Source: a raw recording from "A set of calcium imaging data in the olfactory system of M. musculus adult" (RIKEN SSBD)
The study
Two-photon GCaMP imaging of the adult mouse olfactory system (sensory neuron cell bodies, their axon terminals in glomeruli, and mitral/tufted cells), comparing activity during nasal airflow and during odors at several dilutions.

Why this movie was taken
It is one trial of a concentration series that also has blank and valeraldehyde-mixture trials. The mouse is alive and tracheotomized, with artificial sniffing, one cycle per 0.6 s (inferred). GCaMP3 reports calcium in mitral/tufted cells, inferred to be dendrites in glomeruli. Odor: mixture containing benzaldehyde, 1:900 (inferred from the label 'Bzmix900'; proportions unknown). Both panels show the same 509 x 24 µm strip, 0.66 µm per displayed pixel. Top: fluorescence (gray). Bottom: dF/F against the mean of 48-53 s, blurred by 4 µm: black no change, red +30%, yellow +80%, white +150% or more, blue -25%, cyan -50%. 207 frames, 0.106 s apart, each the mean of 3 scans, cover 48.0 to 69.8 s of a 73 s recording. Stimulus times are not recorded; onset near 55 s is inferred from sampled trials of the series. There is no motion, bleaching or detector-offset correction.

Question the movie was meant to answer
Does calcium in this strip change during the odor trial and, if so, where, when and in which direction?

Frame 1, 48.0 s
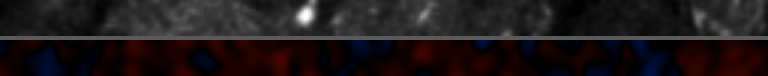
Mitral and tufted cells, the output neurons of the olfactory bulb, are resting here before the presumed odor onset. Their GCaMP3 signal probably comes from apical dendritic tufts in glomeruli: the strip crosses several broad, mottled patches of neuropil, roughly glomerulus-sized, separated by dimmer gaps. One compact, very bright profile between patches could be a tufted cell body or a thick dendrite cut end-on; its brightness alone does not show that it is active.

From other work, each glomerulus gathers axons of sensory neurons expressing one receptor type. Their glutamate depolarizes the tufts, and calcium enters through voltage-gated channels and NMDA receptors. Periglomerular and other interneurons inhibit the tufts and the sensory terminals, so an odor can raise calcium in some glomeruli and lower it in others. Airflow alone can also drive sensory neurons, which are mechanosensitive, so artificial sniffing may sustain a rhythmic background that the odor adds to or suppresses.

The benzaldehyde-containing mixture will test which glomeruli respond, and in which direction. For now, calcium lies close to its baseline mean, with weak, patchy excursions both above and below it that do not fill any whole glomerular territory. A single frame cannot separate sniff-locked activity from noise.

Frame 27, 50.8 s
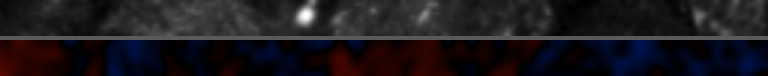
The mitral and tufted cells' dendritic tufts are still at baseline, but that baseline pulses with a regular beat. Their calcium signal crests at about 48.5, 49.1, 49.7 and 50.3 s and dips between, one cycle per 0.6 s, and by 50.8 s the next crest is building in the central patch. The swings are small, about 7-8% either side of baseline in the central patch and 5% in the broad patch before it, and each reverses within a third of a second, so none is a lasting response.

Neighbouring glomeruli pulsing at the artificial-sniff rate fit a shared drive, probably airflow stimulating sensory neurons on each sniff; in other work, nasal air intake alone drives such rhythmic activity (PMC5179112). The neuropil hardly shifts sideways with each cycle, but slight movement through focus could still contribute. The very bright profile follows by only 1-2%, which argues against a simple illumination change and gives no sign that this cell or dendrite is active. An odor response must outlast this fluctuation or exceed it.

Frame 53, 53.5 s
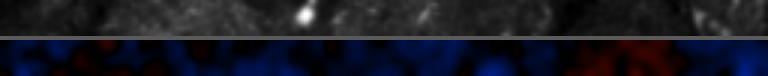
The mitral and tufted cells keep pulsing with the sniff rhythm and show no odor response. Their dendritic calcium dips near 51.2, 51.8, 52.4 and 53.0 s and crests near 51.5, 52.1, 52.7 and 53.3 s, 0.6 s apart. The broad patch before the bright profile makes its largest crest so far, about +9%, at 52.1 s, but falls back at once. At 53.5 s most of the strip is on the next downswing, a few per cent low.

This spacing matches the inferred artificial sniff, which fits airflow-driven input shared by many glomeruli, with some movement through focus still possible.

The dim territory beyond the central patch pulses more weakly and about 0.08 s later than the central patch, so it is slightly high at 51.7 and 53.5 s while its neighbours are low. The broad patch runs about 0.035 s late. These delays hold over many cycles, so noise does not easily explain them. Glomeruli differ in sniff timing in other work, and each may receive its airflow drive at its own phase.

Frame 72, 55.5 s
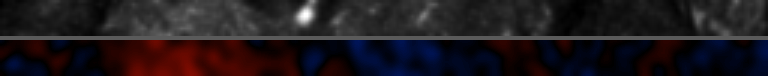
The dendritic tufts of one glomerular patch, the broad one before the very bright profile, appear to be starting a response of their own. At 55.5 s their calcium signal jumps from about −6% to +9% in one frame, twice as large as any earlier one-frame rise in this patch. Its neighbours are only leaving their trough: the central patch is still about 3% low and the dim territory is unchanged. Until then all moved nearly together: up near 53.9, 54.5 and 55.1 s, down near 54.2, 54.8 and 55.4 s.

That 0.6 s alternation is the sniff rhythm, so this rise begins as the next shared upswing starts, probably with an inhalation.

Movement should not lift one patch so much more than its neighbours. Sensory neurons whose receptor binds a mixture component probably now excite these tufts, although stronger airflow drive would look the same at first. The central patch's dip at 55.4 s matches earlier troughs, so it is not evidence of inhibition. The rise is only one frame old and must persist.

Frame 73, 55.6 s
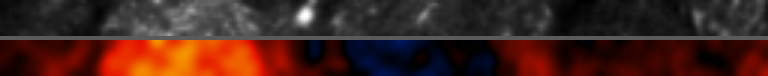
The mitral and tufted cells of one glomerulus are now responding strongly, probably to the odor. Within one 0.1 s frame, calcium in the broad patch before the bright profile climbs from about +10% to roughly +35 to 55%, well beyond any earlier swing. The rise fills a territory about 100 µm wide and falls off sharply at the neuropil border, so the active unit is probably a single glomerulus. Its raw fluorescence brightens in place, which argues against tissue movement. In this series' no-odor trial the same territory also rises near this time, but less steeply and about half as far, so part of the drive may come from the air stream or residual odor.

Such abrupt, patch-wide recruitment fits a synchronized volley from sensory neurons sharing one receptor, probably carried in by an inhalation. In other work, glutamate spillover helps excite mitral cells within a glomerulus, weakly at first and then steeply as input grows (PMC6709216).

The neuropil between this glomerulus and the bright profile and the narrow area beyond the central patch rise to about +15 to 18%, already above their sniff-related swings. The central patch stays near baseline; the bright profile shows no clear rise.

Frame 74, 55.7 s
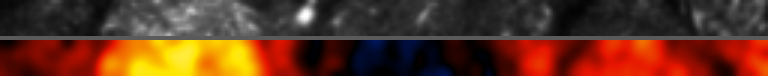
Several more groups of mitral and tufted dendrites have joined the response, about 0.1 s behind the first. In the dim territory beyond the central patch, calcium jumps within one frame from about +6% to +20 to 40%. The raw neuropil brightens slightly in place, so this is more than noise. The patch at the far end and the narrow area before this territory reach a similar level, about +30%, having started one frame earlier at +12 to 15%. Meanwhile the first glomerulus keeps climbing, to about +55 to 85%, still confined by its border.

All probably follow the same inhalation. In other work, glomeruli activated earlier in a sniff tend to respond more strongly, and the earliest ones carry odor identity most reliably (PMC12236928). Slower interneuron or sensory-terminal input could also delay the second, and GCaMP3 hides small early calcium rises.

The central patch sits at baseline, though its rhythm was due to crest here at about +6 to 8%. A missing crest is compatible with mild suppression or with a shift in its timing; one cycle cannot decide.

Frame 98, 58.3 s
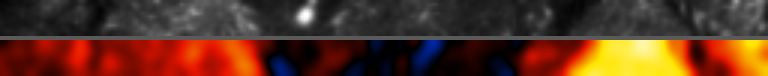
The two responding glomeruli now follow different time courses, both with a sniff ripple on top. In the first, mitral and tufted dendritic calcium peaks near +120% at 56.3 s, crests again at about +108% at 56.7 s, then falls to roughly +27% by 58.3 s. The second reaches about +95% at 56.3 s and then oscillates with every sniff, cresting near +110% at 56.9, 57.5 and 58.1 s and falling to about +65-73% at 56.6, 57.2 and 57.8 s. The far-end patch has also become a clear, sustained responder, rippling between about +50 and +90%.

Because the others persist, the first glomerulus's decline is probably local: receptor adaptation, or feedback inhibition of its sensory terminals or tufts. The second's lasting response weakens my suggestion that its delay meant weaker odor binding.

The central patch keeps its small ripple around baseline. Its thin oblique process drops about 20% below its pre-odor brightness, far more than its surroundings, though the tissue hardly shifts sideways. This fits a local fall in excitation or inhibition of that process; a slight change of focus is not excluded. In the no-odor trial the same process brightens with its surroundings.

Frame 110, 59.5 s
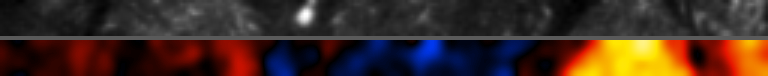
The mitral and tufted dendrites of the first glomerulus are still winding down, with a clear sniff ripple. Their calcium falls to about +24% at 58.4 s, +19 to 24% at 59.0 s and +7% at 59.5 s, while the crests between sink from about +42% at 58.6 s to +34% at 59.1 s. The fading is thus a fall in both crests and troughs, 0.6 s apart.

The second glomerulus stays active but pulses even more strongly in absolute terms: it crests near +110% at 58.7 and 59.3 s and falls to about +75% between. Its crests come about 0.1 s after the first glomerulus's. This resembles their staggered onset, so each probably has its own sniff phase, set by receptor, odor sorption or local inhibition. Whole-tissue movement explains such offsets less easily.

The central patch ripples too, between about +9% at 58.7 s and −6% at 59.0 and 59.5 s, no wider than before the odor, and also crests about 0.1 s after the first glomerulus. Its oblique process stays lower than its surroundings, at about −15% in troughs, consistent with inhibition or lost excitation, though a focus shift remains possible.

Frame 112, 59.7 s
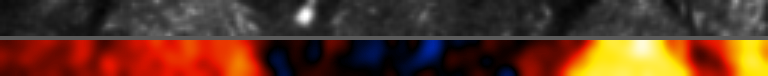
The mitral and tufted dendrites of the first glomerulus are being driven again, probably by the next inhalation. Their calcium climbs from about +7% at 59.5 s to +31% at 59.7 s, and the raw neuropil brightens in place. That is only slightly below the previous crest of +34%, so the deep trough did not mean that this sniff recruits these tufts much less. They now respond phasically, probably falling nearly quiet between volleys.

The second glomerulus is recruited by the same sniff, a little later: its calcium is still falling at 59.6 s, to about +72%, and reaches +95% by 59.7 s. It therefore gains about as many points as the first, but from a level that never empties. Sustained firing beneath the volleys or slower calcium clearance could keep it there.

The central patch is lowest at 59.6 s, about −9%, while the first glomerulus is already rising, and approaches baseline only at 59.7 s. This lag of about 0.1 s supports separate sniff phases over simple whole-tissue movement. Its oblique process remains low, leaving inhibition, lost excitation or a focus shift unresolved.

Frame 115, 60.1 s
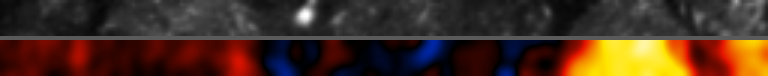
The mitral and tufted dendrites of the first glomerulus lose most of their calcium between sniffs. From about +31% at 59.7 s, the territory falls to roughly +9% by 60.1 s, one sniff after the 59.5 s trough. Excitation has probably lapsed until the next inhalation, leaving extrusion and buffering to clear calcium. The margin nearest the bright profile stays higher, near +20%, so some dendrites may be driven longer or clear calcium more slowly.

The second glomerulus crests at about +108% near 59.8 s, roughly 0.1 s after the first, and has dropped to +87% by 60.1 s. It thus loses calcium nearly as fast as its neighbour once its volley ends, so very slow clearance is unlikely to be what holds it high. Input that continues between volleys is more likely.

The central patch rises to about +7% at 59.9 s, then returns to baseline by 60.1 s, still behind the first glomerulus. The far-end patch weakens from about +86% to +62%, in step with the first. These different delays leave only limited room for shared tissue movement. The oblique process remains lower than its surroundings throughout.

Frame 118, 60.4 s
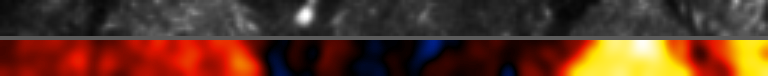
The mitral and tufted dendrites of the first glomerulus are being recruited by what is probably the next inhalation. Their calcium stays near +9% at 60.2 s, jumps to about +23% by 60.3 s and reaches roughly +27% at 60.4 s. This is slightly below the +31% of 59.7 s, so each volley still delivers similar excitation, with only mild further adaptation over this cycle.

The second glomerulus sinks to about +74% at 60.2 s, then climbs to +100% at 60.4 s with its core near +116%; the far-end patch swings from about +59% to +81%. The second's sustained level therefore carries a deep ripple of about 35 points, larger than the first glomerulus's. It starts rising by 60.3 s, along with the first, so their difference shows mainly in the timing of crests, not necessarily in each onset.

The central patch sinks further through 60.3 s, to about −6%, while the first glomerulus climbs, then returns near baseline. That repeated lag favours separate sniff phases over shared tissue movement. Its oblique process follows the same ripple but stays below its surroundings, so any inhibition is modulated rather than constant; a focus shift remains possible.

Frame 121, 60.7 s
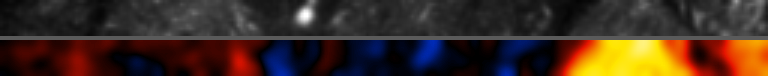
The mitral and tufted dendrites of the first glomerulus have lost nearly all the calcium from the last volley. The territory falls from about +27% at 60.4 s to +12% by 60.6 s and +5% at 60.7 s, one sniff after the 60.1 s trough. Troughs approach baseline and crests are shrinking too, so a sustained component is probably fading beneath sniff-locked excitation. A small area dips just below baseline, but pre-odor troughs did too, so this need not be inhibition. The margin nearest the bright profile again stays higher, near +20%, making a local difference in drive or clearance more likely than noise.

The central patch crests at about +7% at 60.5 s, when the first glomerulus is already falling, so its lag recurs; the second glomerulus crests then too, near +107%. By 60.7 s all are falling: the second has dropped to about +79% and the far-end patch to about +53%. A pause in inhaled drive that reaches each glomerulus at its own phase probably explains this.

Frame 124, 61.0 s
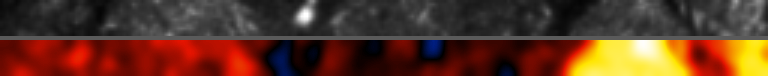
The mitral and tufted dendrites of the first glomerulus are answering what is probably another inhalation, but more weakly. Their calcium edges up to about +9% at 60.8 s, climbs quickly to +20% at 60.9 s, then levels off there at 61.0 s. One sniff earlier the crest was +27%, and before that +31%, so the volley itself is shrinking, through adaptation, feedback inhibition or falling odor. The neuropil before this glomerulus rises alongside it, suggesting shared airflow drive.

The second glomerulus dips to about +71% at 60.8 s, then climbs to +102%, its core near +119%. Its crests hold while the first's weaken, which argues against a uniform loss of odor drive.

The central patch is lowest at 60.8 s, about −8%, when the first glomerulus is already turning upward, and rises above baseline only at 61.0 s, repeating its lag. Part of its oblique process recovers too, while the rest stays slightly low; the process thus still carries the sniff rhythm, but that does not settle whether its lower level comes from inhibition, lost excitation or focus.

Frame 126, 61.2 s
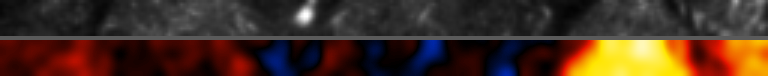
The mitral and tufted dendrites of the first glomerulus let the last volley go without a higher crest, so that volley was indeed smaller. Their calcium falls from about +20% at 61.0 s to +15% at 61.1 s and +7% at 61.2 s; the previous crest reached +27%. Each inhalation now probably recruits fewer spikes, through adaptation or feedback inhibition, while clearance empties the tufts as before. The margin nearest the bright profile, which held near +20% in earlier troughs, also sinks to about +10%, so its extra drive is fading too.

The second glomerulus crests at about +103% at 61.1 s and is starting down again, at +92%, while the far-end patch drops from about +82% to +60%. Its high level therefore still rests on input that persists between volleys.

The central patch crests at 61.0-61.1 s, about +5%, as the first glomerulus is already losing calcium, and is back at baseline by 61.2 s. Its lag of roughly 0.1 s therefore recurs, and it is shared more closely with the second glomerulus than the first. Its oblique process dips again.

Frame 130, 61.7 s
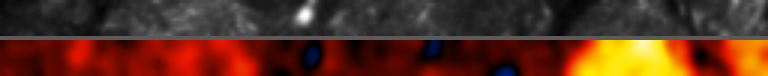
The mitral and tufted dendrites of the first glomerulus complete another sniff cycle. Their calcium clears to baseline at 61.3 s, one sniff after the 60.7 s trough, edges up at 61.4 s, then jumps to about +20% at 61.5 s and holds there at 61.7 s as the raw neuropil brightens in place. This equals the 61.0 s volley, so the shrinkage I described has at least paused. With the trough at baseline, what remains is probably almost purely sniff-locked drive.

The second glomerulus sags to about +70% at 61.3-61.4 s, no deeper than in earlier cycles, but its new crest at 61.5 s reaches only +84% where previous ones passed +100%. The far-end patch likewise manages only about +67% and is already down to +56% by 61.7 s. Their odor-period drive is therefore starting to weaken with this inhalation.

The central patch stays about 8% low at 61.4 s, when the first glomerulus is already rising, and reaches about +7% only at 61.7 s, so its lag recurs. Its oblique process recovers to near baseline at this crest, which weakens steady inhibition as an explanation of its dimness.

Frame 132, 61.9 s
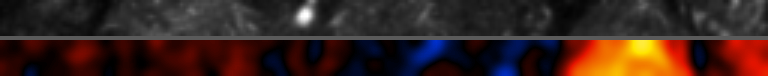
The mitral and tufted dendrites of all the responding glomeruli now lose calcium together, so excitation is probably lapsing between inhalations while the odor-period drive also ends. The first glomerulus falls from about +21% at 61.7 s to +14% at 61.8 s and +7% at 61.9 s, near its expected trough one sniff after 61.3 s.

The new feature is the second glomerulus: it drops to about +58%, below every trough since 56.6 s, with only the core still near +70%. The far-end patch falls to about +26%. This supports fading sustained drive, and a drop this fast makes slow clearance a poorer explanation for the earlier high level. Because separate glomeruli fall at once, a change in the stimulus is more likely than adaptation in each. In this series' no-odor trial the weaker responses also end at about this time, which fits a timed end of the stimulus, though that time is not recorded.

The central patch dips slightly below baseline and its oblique process falls again, an ordinary downswing. Movement is unlikely to cause the main drop, since the tissue hardly shifts.

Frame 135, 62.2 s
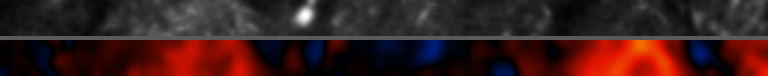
The second glomerulus's mitral and tufted dendrites are losing their sustained excitation, while the first glomerulus still answers what is probably a new inhalation. Calcium in the first clears to near baseline at 62.0 s, barely recovers by 62.1 s, then jumps to about +16% at 62.2 s as its raw neuropil brightens. This is close to the 61.5 s volley, so its sniff-locked drive persists.

The second glomerulus instead keeps falling, from about +58% to +45%, +35% and +32%, and does not turn upward with this inhalation. At 61.3-61.5 s it had sagged and partly recovered, so this is a collapse of its sustained drive, with clearance emptying the dendrites. Calcium lingers longest in an arched band, perhaps particular dendrites. The far-end patch settles near +17%.

The odor is probably leaving, since the weaker responses of this series' no-odor trial end at the same time. Airflow may sustain part of the first glomerulus's rhythm, though its rise exceeds the pre-odor swings. The central patch dips to about −8% at 62.0-62.1 s, then returns near baseline as the first glomerulus jumps.

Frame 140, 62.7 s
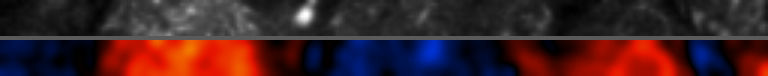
The first glomerulus's mitral and tufted dendrites regain strong sniff-locked excitation, so the shrinkage I described at 61.0 s was temporary. Their calcium crests near +23% at 62.3 s, falls to about +10% at 62.5 s without reaching baseline, then leaps from +16% to +34% at 62.7 s as the raw neuropil brightens throughout. Steady loss of excitability does not explain this; falling odor may relieve adaptation or feedback inhibition. Airflow alone is a poor explanation, because the same territory stays at baseline at this stage of this series' no-odor trial.

The second glomerulus pauses near +32% at 62.3-62.4 s, perhaps a weak answer to the last inhalation, then sinks to about +21-23%, its arch still highest. The far-end patch reaches baseline before partly recovering.

The central patch falls to about −12% at 62.6 s, its oblique process to about −22%, while the first glomerulus is already rising; both recover partly by 62.7 s. This lag again favours separate timing. The trough is a few per cent deeper than any before, and the preceding crest barely passed baseline. Lost excitation or inhibition could do this, and some movement through focus may contribute.

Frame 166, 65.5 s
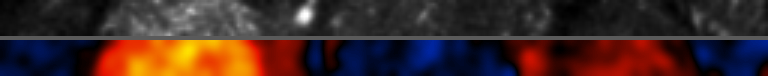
The mitral and tufted dendrites of the first glomerulus enter a second, sustained phase of excitation. Their calcium climbs sniff by sniff, cresting near +52% at 62.9 s, +69% at 63.4 s, +76% at 64.1 s and a maximum of about +80% at 64.6 s, then +74% at 65.2 s. The troughs between rise too, from +30% at 63.1 s to +48% at 64.4-64.9 s, well above the baseline reached at 61.3 s. A tonic component has therefore returned beneath the volleys, so my idea of almost purely sniff-locked drive was only briefly true.

The second glomerulus partly recovers to about +43% at 62.9 s, so its collapse was not final, then fades to +16% by 65.5 s. The opposite trends argue against shared movement. No such second phase appears in this series' no-odor trial. If odor has left the nose, this resembles an off-response, perhaps through release from inhibition; recovery from sensory adaptation during lingering odor fits too.

The narrow area before the second glomerulus pulses with each sniff, to about +30%. The central patch swings between about +2% and −13%, now in step with the first glomerulus, so the first's earlier phase lead has gone.

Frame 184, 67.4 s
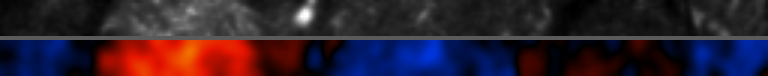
The mitral and tufted dendrites of the first glomerulus remain tonically excited, with sniff-locked volleys on top. Their calcium crests near +73% at 65.9 s, +67% at 66.4 s and +65% at 67.0 s, while the troughs deepen from about +43% at 65.6 s to +37% at 66.7 s and +32% at 67.4 s. As in the first response, the sustained component seems to fade while each inhalation, 0.6 s apart, still recruits the tufts well.

The second glomerulus dwindles to near baseline by 67.4 s, so its response has essentially ended. The narrow area before it still pulses, between about +5% and +27%.

The central patch now swings together with the first glomerulus, within about 0.01 s, from about +2 to 4% at crests to −11% at troughs. The far-end patch is near baseline at crests and about 10% low at troughs. Shared airflow drive could do this, with inhibition or movement adding to it. The first glomerulus's lead of about 0.1 s during the earlier response has disappeared even though it is still strongly active, so calcium level alone does not set its sniff phase. The oblique process stays lower than its surroundings, as before.

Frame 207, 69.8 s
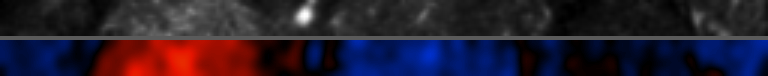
The mitral and tufted dendrites of the first glomerulus remain excited as the movie ends, but their second response is fading. Their calcium crests at about +57% at 68.3 s, +53% at 68.8 s and +50% at 69.5 s, while the troughs sink from +32% at 68.0 s to +23% at 69.8 s. These points follow the 0.6 s sniff. Adaptation or lessening input probably erodes the tonic component beneath the airflow-locked volleys.

The second glomerulus hovers around baseline, confirming that its response is over, while the narrow area before it still pulses to about +20%.

The central patch rises slightly above baseline at 68.2, 68.8 and 69.4 s and falls about 10% below it at the troughs. It now crests about 0.02 s before the first glomerulus, close to the order they had before the odor. The first glomerulus's earlier lead therefore accompanied its first response and has gone. The oblique process nearly recovers at these crests, so "stays lower" overstates a steady deficit; phasic inhibition, lapsing drive or movement could explain the dips.

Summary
Mitral and tufted cells receive odor input through dendritic tufts in glomeruli, where sensory axons excite them and local interneurons restrain them. Before 55.4 s, their calcium pulsed by only 5-10% around baseline, once per 0.6 s, probably through airflow-driven input with some tissue movement.

At 55.5-55.7 s, one broad glomerulus began responding; the second, beyond the central patch, and the far-end patch followed about 0.1 s later. The first peaked near +120% at 56.3 s, then declined into pulses 0.6 s apart, its troughs reaching baseline by 61.3 s. The second pulsed between about +70 and +110% until 61.1 s, collapsed to about +32% by 62.2 s, partly recovered, and ended by 67.4 s. The far-end patch fell with it.

From 62.7 s, the first glomerulus entered a second excited phase, cresting near +80% at 64.6 s and still at +23% in the 69.8 s trough. Glomeruli therefore probably transform one odor into different time courses through receptor binding, adaptation, inhibition and sniff-locked drive.

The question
The movie answers partly. Calcium clearly changes, and where and when it rises is well shown: 48.0 s is near baseline, whereas 55.7 s shows separate territories active, and the far-end patch is strong by 58.3 s. The 60.4 and 61.9 s frames show the second glomerulus outlasting the first, and 69.8 s shows only the first still clearly raised.

The link to odor is only partly shown. In one no-odor trial of this series the same territories also rise at about 55.4-56 s and fall by about 62 s, but to about +50-55% in the two glomeruli, half of what is seen here. Airflow or residual odor may thus contribute. The doubled response and the second phase, absent from that trial, are probably due to odor. The shared end near 61.5 s suggests that stimulation stopped then, but no stimulus time is recorded.

Decreases are less certain. The central patch averages close to baseline in the first response and about 5% below it from 63 s, dipping 10% or slightly more at late troughs, including 69.8 s. In the no-odor trial it rises 15-20% in the first seconds, so odor may suppress it. Its oblique process dims by 20-30% without an obvious sideways shift. Inhibition, lost excitation and a focus change remain possible; in other work, calcium decreases in these cells nearly always accompanied less glutamate input (PMC8059884).

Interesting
1. The first glomerulus is re-excited from 62.7 s as the second fades. This could be an off-response, release from inhibition, or recovery from adaptation as odor falls. I am confident of the opposite trends, and fairly confident that airflow alone is not the cause. Recording odor concentration at the nose, varying odor duration and imaging sensory terminals would separate these.

2. The first glomerulus nearly empties between sniffs by 61 s, while the second never falls below about +70% although its sniff ripple is larger, about 35 points against 20. The second's fast falls within each cycle and near 62 s argue against slow clearance alone, so its input was probably sustained. I am moderately sure; any unsubtracted detector offset would dilute, not inflate, its percentages. Changing sniff rate and imaging glutamate release would test this.

3. The first glomerulus changes its place in the sniff. It crests about 0.035 s after the central patch before the response, about 0.1 s before it at 57-61.7 s, and together with it by 64-65 s. In the no-odor trial it always lags. Stronger responses come earlier in other work (PMC12236928), so odor probably advances its timing, and a shared movement cannot easily reverse the order. Confidence is moderate, since only one odor trial and one blank were compared. Recorded airflow and repeated trials would test it.

